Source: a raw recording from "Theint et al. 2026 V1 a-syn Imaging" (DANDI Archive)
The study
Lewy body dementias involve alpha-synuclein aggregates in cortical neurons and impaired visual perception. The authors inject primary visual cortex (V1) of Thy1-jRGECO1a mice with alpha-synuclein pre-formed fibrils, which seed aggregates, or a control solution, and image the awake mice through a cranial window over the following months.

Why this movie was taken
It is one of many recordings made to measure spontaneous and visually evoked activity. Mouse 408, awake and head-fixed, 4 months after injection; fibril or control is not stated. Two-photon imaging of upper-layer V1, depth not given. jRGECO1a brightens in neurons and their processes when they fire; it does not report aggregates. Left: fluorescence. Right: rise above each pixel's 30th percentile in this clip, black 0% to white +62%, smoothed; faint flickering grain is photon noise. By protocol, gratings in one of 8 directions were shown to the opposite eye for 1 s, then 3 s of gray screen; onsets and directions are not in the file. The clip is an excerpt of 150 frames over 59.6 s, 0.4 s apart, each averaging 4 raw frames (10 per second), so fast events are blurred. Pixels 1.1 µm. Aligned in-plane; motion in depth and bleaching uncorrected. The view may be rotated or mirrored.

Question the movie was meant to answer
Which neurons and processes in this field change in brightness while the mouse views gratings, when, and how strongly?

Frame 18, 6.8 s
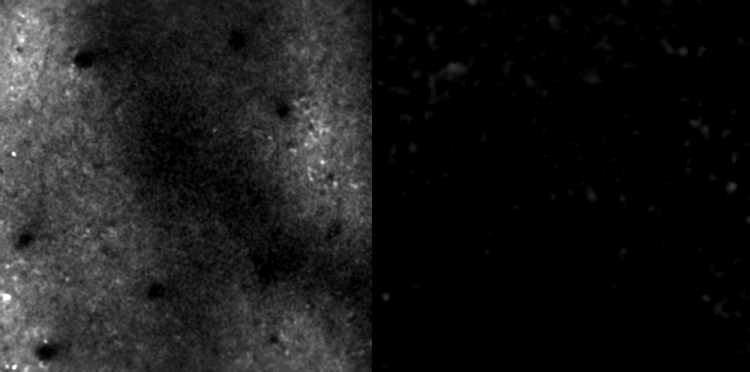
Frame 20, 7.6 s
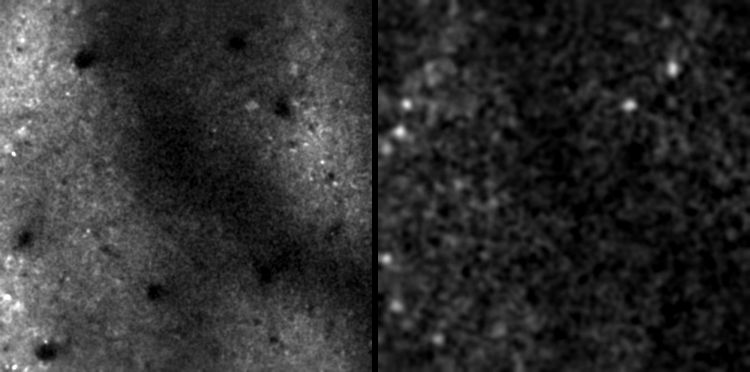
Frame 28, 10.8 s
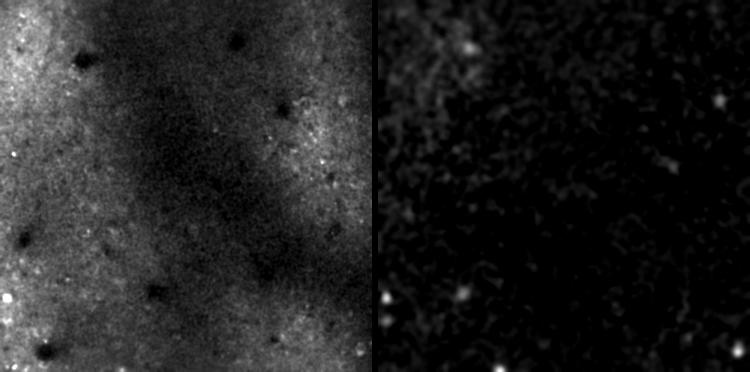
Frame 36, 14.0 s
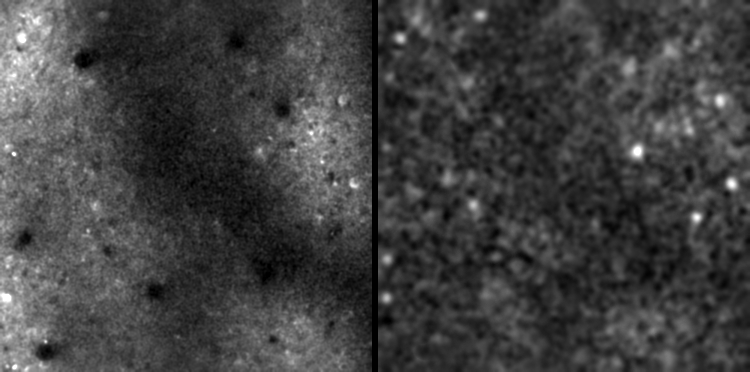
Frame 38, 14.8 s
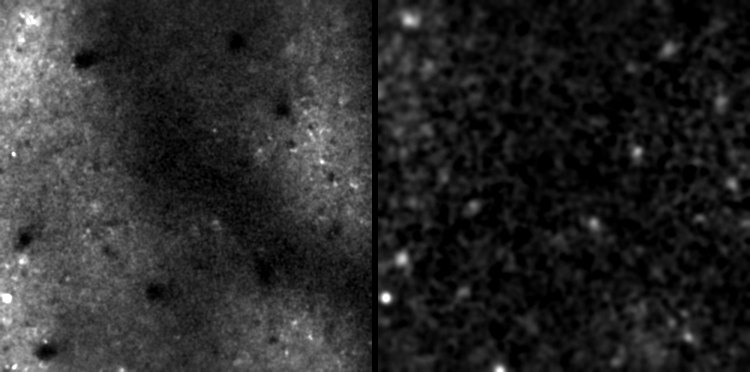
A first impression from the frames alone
Responses appear to repeat every 32 s, as a fixed-order run of 8 gratings would predict. Seen: the strongest neuropil lifts come at 2, 14 and 26 s and again at 34, 46 and 58 s, exactly 32 s later. Single cells follow suit. The shadow-margin soma fires at 14.4 and 26.4 s, then at 46.4 and 58.4 s. The corner neuron rises at 2, 14, 22 and 26 s, then at 34, 46, 54 and 58 s. The neuron beyond the cluster fires near 6.4, 14.4, 18.4 and 26.4 s and is raised again near 38.4, 46.4, 50.0 and 58.0 s. The fall below baseline after the lift is missing after both the 14 s and 46 s lifts. Known from the protocol: 8 directions at 4 s each make 32 s. Inference: the order may be fixed, so most directions appear twice and response selectivity can be tested here without knowing the labels, which goes beyond the summary's statement that tuning cannot be tested. If three of the seven lifts from 34 to 58 s are strong, a chance match to the first three is 1 in 35, but I chose the comparison afterwards. The match is imperfect: the falls near 10.8 and 42.8 s differ, and the lifts at 6 and 10 s are close to the strong ones.

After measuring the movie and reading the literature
Visual responses recur after 32 s, cause unproven
In one minute of recording from a mouse's visual cortex, strong and weak responses to moving-stripe pictures recurred in nearly the same order 32 seconds later, which a fixed cycle of eight pictures would explain, but only one cell shows this independently of the whole-field signal.

The two decisive tests, the stimulus log and the full recording, cannot be run here. A third, whether the cell population repeats beyond the shared field brightness, was run and failed (p=0.88). What follows is therefore a real pattern with an unproven cause.

The neuropil of this field brightens on a 4 s cycle, explaining 48% of whole-field variance. Lift size varies between trials, and the variation recurs: seven lifts from 2 to 26 s and seven from 34 to 58 s correlate at 0.89 (p=0.004, also against the best of lags 1 to 9). The first reader's timing is right for the strong lifts.

Of the three named cells, one adds independent evidence. The corner cell, surround subtracted, is high at 2, 14, 22 and 26 s and again at 34, 46, 54 and 58 s. At 22 and 54 s the neuropil lift is weak. Its repeat survives regressing out the neuropil lift, but marginally (p=0.014; 0.049 against all lags; 0.061 with stronger surround subtraction). The shadow-margin soma repeats (p=0.008) but not beyond the neuropil (p=0.17). The neuron beyond the cluster does not pass, and the claimed repeat of the missing dip is not significant (p=0.10).

Across 80 spots picked blind to lag, the summed pattern favours 32 s (p=0.002), yet only 7 spots pass individually where 4 are expected, and 9 pass at 12 s. The 12 s lag is as strong because strong responses lie 12 s apart in each pass; a shared arousal fluctuation could do this.

Of four other grating movies, one, from the same mouse, shows a 32 s excess, and only after population-mean removal; none repeats it in whole-field lifts. The spontaneous movie shows none. Planted repeats were detected in at most about a quarter of runs, so absences say little.

Display baseline, frame averaging, in-plane motion and duplicated frames do not explain the recurrence. The 60 s excerpt, holding under two cycles, is the main weakness.

A fixed order of eight gratings remains the likeliest explanation, about 50%. It is an inference about protocol: the record is silent on order and the paper could not be opened. Ordered presentation is ordinary practice, as in PMC8397766, where 12 directions were shown in order and reliability measured. Nothing here bears on synuclein.

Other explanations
1. Random or block-random order, chance match: about 30%. For: comparison and cells chosen after looking; 7 pairs; 7 of 80 spots is barely above the 4 expected; r8 reaches 0.95 at one of ten offsets even in the spontaneous movie. Against: 32 s is set by protocol (8 x 4 s), and the neuropil p stays 0.004 against lags 1-9.
2. Shared arousal or movement fluctuation of about 12 s with a slip: about 15%. For: strong lifts are 12 s apart within each pass; lag 3 as strong as lag 8; population effect lies along the shared amplitude. Against: a plain 12 s rhythm predicts 38 and 50 s, not 34, 46, 58 s; corner cell's 22/54 s response. Behaviour is not available.
3. Motion, focus, bleaching or frame duplication: about 5%. Depth motion is uncorrected and cannot be tested. Against: shifts at most 0.3 px, detrended signal, no duplicate frames.
4. Neuropil bleed-through into cells: sufficient for the margin soma and the neuron beyond the cluster on the numbers here (p=0.17 and 0.36 after lift regression); not for the corner cell (p=0.014; 0.049 against all lags).
Processing: traces came from the left panel at fixed contrast, so the 30th-percentile baseline of the right panel cannot make the repeat. Averaging 4 raw frames gives 10 frames per 4 s trial and blurs but creates no 32 s lag. The 60 s excerpt is the real limit: it holds under two cycles, so a chance match cannot be excluded.

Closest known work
Nearest opened: PMC8397766 (passages). Awake mouse V1 two-photon imaging; 12 grating directions 'presented in order', 2 s with 4 s gray, 8 repeats, between-trial reliability per cell. Same: an ordered grating set cycled as a unit, and reproducible trial responses. Differs: GCaMP6s, known order, no synuclein. Left as new: only that the order might be inferred from recurrence in this unlabelled recording.
PMC10849505 (passages): V1 L2/3 imaging of repeated four-grating sequences; concerns learning of rapid sequences, known order.
PMC8643497 (opened, only reference-list hits): synuclein seeding and cortical two-photon imaging; no grating passages found.
PMC4040453 (search abstract only): V1 response reliability and decoding with known stimuli.

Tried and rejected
Local-ratio soma signal: divides by neuropil and inverts the 4 s response; no lag-8 effect in the main movie (p=0.18-0.39); replaced by surround subtraction. Scanning all offsets of the global signal: n=7 correlations reach 0.8-0.95 somewhere in several movies. First corner-cell location (25,28) in a check caught a neighbour with no repeat (p=0.52); redone at the first reader's cell in a check. Repeat of the post-lift dip: not significant. Population repeat independent of neuropil lift: absent. Nine-stimulus cycle (lag 9): below chance in the main movie. Opposite-direction similarity at lag 4, expected for 45-degree steps: not seen in the main movie. Summed evidence over the four other grating movies: p=0.004, 0.035 corrected over lags 1-10; without rec_16235997 p=0.054, 0.48 corrected. Cell matching across movies: not possible, fields differ.

